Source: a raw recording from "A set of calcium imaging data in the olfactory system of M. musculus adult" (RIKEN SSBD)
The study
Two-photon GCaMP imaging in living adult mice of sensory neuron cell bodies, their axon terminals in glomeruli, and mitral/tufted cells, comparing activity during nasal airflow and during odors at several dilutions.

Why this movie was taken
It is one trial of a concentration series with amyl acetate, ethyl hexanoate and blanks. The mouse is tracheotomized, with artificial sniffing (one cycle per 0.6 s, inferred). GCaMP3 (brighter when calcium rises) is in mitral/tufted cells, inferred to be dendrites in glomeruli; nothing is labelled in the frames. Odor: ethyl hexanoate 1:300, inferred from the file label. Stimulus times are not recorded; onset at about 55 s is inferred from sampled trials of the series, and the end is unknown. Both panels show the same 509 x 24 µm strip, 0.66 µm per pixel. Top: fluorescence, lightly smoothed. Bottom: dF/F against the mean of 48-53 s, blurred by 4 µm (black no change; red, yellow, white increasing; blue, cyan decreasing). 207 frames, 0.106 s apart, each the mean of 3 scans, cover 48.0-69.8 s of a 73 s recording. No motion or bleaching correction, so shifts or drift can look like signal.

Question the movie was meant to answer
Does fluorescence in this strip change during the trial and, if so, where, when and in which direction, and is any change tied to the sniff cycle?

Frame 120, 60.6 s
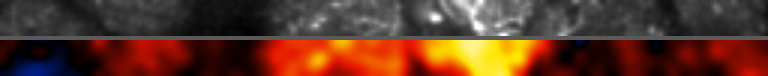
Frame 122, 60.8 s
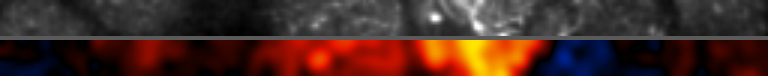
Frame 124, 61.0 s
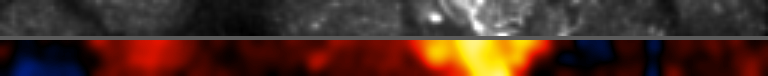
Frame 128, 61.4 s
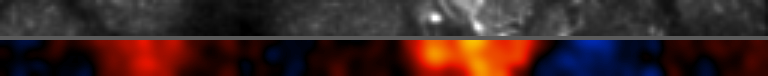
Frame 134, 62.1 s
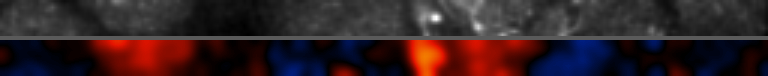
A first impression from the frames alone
One juxtaglomerular cell or dendrite builds a slow, sniff-independent calcium plateau as the surrounding tufts shut down. Seen: the border band was nearly unchanged at 55.1 s. By about 60.6-61.0 s its edge is filling in. The structure is clearly separate by 62.1 s, holds 53-58% above rest from about 63 to 66.5 s with almost no 0.6 s ripple, and is near rest by 69.8 s. The neuropil on both sides is at or below rest for most of this time. From the notes: it was earlier and stronger at 1:100, present with amyl acetate and absent in a blank. Known: tufts here follow single sniffs, so GCaMP3 alone does not explain a plateau lasting seconds. Inference: a persistently active external tufted or similar cell, perhaps slowly charged by repeated glomerular input or released from inhibition. A slow, odor-linked focus change bringing a labelled cell into the plane is the main rival.

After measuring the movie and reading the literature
Quiet cell lights up when neighbouring glomerulus shuts down
In one mouse's smell centre, a small cell-like structure between two odor-processing units stayed nearly silent while the unit on its left was active, then glowed for several seconds once that unit fell silent, in three of four odor trials but not in the one where that unit barely responded, nor in a blank.

First the limits: one structure, one mouse, one trial per condition, no static dye, no other depth, no cell identity. Cause and mechanism are untested.

Between two odor-responsive glomeruli lies a faint structure about 10 x 6 um with a narrow tail. In this trial it does little while odor drives both glomeruli, takes off at 61.25 s, peaks near 64.4 s at +1.9 and is mostly gone by 69.8 s. The event is real. It has the structure's own shape, over 30 times the template's pre-odor maximum here; the dark flank stays flat, neighbours barely move, and regression leaves almost all of it. Averaging three scans, smoothing and display scaling can soften it but not create a local event 5 s long; the excerpt could hide a late tail or earlier events.

It occurs in 3 of 4 odor trials and not in the blank, where only a weak, broad rise of about a fifth the size appears. The other trials change its meaning. In two of three events the right glomerulus is still strongly active. What all three share is the left glomerulus falling silent: below +10% at 61.25, 57.12 and 56.69 s, with take-off at 61.25, 57.55 and 57.50 s. Where the left tuft hardly responded there is no plateau. Slow charging is unlikely, since accumulated left input at take-off differs threefold, and a plain odor-off response is unlikely, since at 1:100 take-off comes about 3.5 s before the probable odor end.

Against this reading: lags vary and change sign at the strictest criterion; in one trial a second glomerulus collapses at about the same time; and the ending follows clear left recovery only with amyl acetate, 1 of 3. Sniff independence is weakly tested in this trial, where rhythm had faded everywhere, but holds at 1:100.

I infer a delayed or OFF-type response of a juxtaglomerular cell or principal dendrite of the left glomerulus. A slow response to strong odor that shares its cause with left adaptation is the main rival and cannot be separated here.

Nearest paper opened: PMC3578271, with OFF juxtaglomerular cells and weak sniff modulation in single cells. Slow mitral and interneuron responses are also known, while no external tufted OFF responses were seen in almost 1000 cell-odor pairs (PMC4219419). What is left as new is only the timing to glomerular silence during odor, seen in two events. The source paper could not be read. Random odor durations, a static dye with volume imaging, and tracing of the cell would decide it.

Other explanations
1. Slow, late response to strong odor, sharing its cause with left adaptation (30%). For: slow mitral and interneuron responses are published; both latencies shorten from 1:300 to 1:100; at 1:100 a second glomerulus also collapses. Against: close timing to the left collapse in 3 of 3. Not separable here.

2. Gradual charging by repeated glomerular input (5%). Against: accumulated left signal at take-off is 5.7, 1.8, 1.7; right signal 5.8, 2.1, 3.1, yet 5.6 at 1:8100 without plateau.

3. Inhibitory cell that silences the left tuft (5%). Against: at the +10% criterion the tuft falls before or with take-off in 3 of 3; in the main trial, at the zero criterion, take-off precedes by 0.4 s. It could help to hold silence.

4. Labelled astrocyte (5%). For: slow; astrocyte responses to 10 s odors are cited in PMC3578271. Against: labelling inferred mitral/tufted; compact body with one tail.

5. Focus shift (4%). For: no static dye; drifts up to 0.8 px at 1:100. Against: in-place reversal, local match 0.94-0.97 just right of the structure in the three positive trials, flank flat, odor-specific timing.

6. OFF response to odor removal (1%). Fits the main trial alone. Against: take-off at 1:100 is at 57.55 s, while a distant glomerulus peaks at 61.8 s in all three ethyl hexanoate trials, suggesting (inferred) odor end near 61 s.

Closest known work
Nearest: PMC3578271 (opened), juxtaglomerular neurons in the living mouse bulb. Same: OFF cells (3% of responders), and sniff modulation clear in the glomerulus but greatly reduced in single cells. Differs: OFF timing followed odor offset; in the passages read no cell is timed to its glomerulus falling silent during odor. That timing is all that is left as new.

PMC4219419 (opened by passages): slow-rising, slow-decaying mitral and glomerular interneuron responses; mitral OFF responses occasional; none in almost 1000 external tufted cell-odor pairs, against the reader's external tufted identity.

PMC6597857 (opened by passages): mitral/tufted excitation outlasting sensory input, often over 4 s; follows inhalation, not glomerular silencing.

PMC11908152 (opened by passages): strong odors reduce some mitral/tufted glomeruli, described as not rapid adaptation. Concerns the left tuft only.

PMC5890244 (abstract only): sister cells of one glomerulus with different time courses. Lecoq 2009, peripheral adaptation at high concentration, seen only as a reference in a check.

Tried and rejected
Drift or focus; contamination; saturation and repeated frames; odor-offset timing and an accumulated-input threshold. The first blank ROI was wrong (movie displaced 8-9 px) and was redone. Tried and weakened: plateau end tied to left recovery (1 of 3), and uniqueness of the left collapse within each trial. Whole-strip sharpness follows activity and is no focus test. Seven searches on the event and three on the source found no description of it.

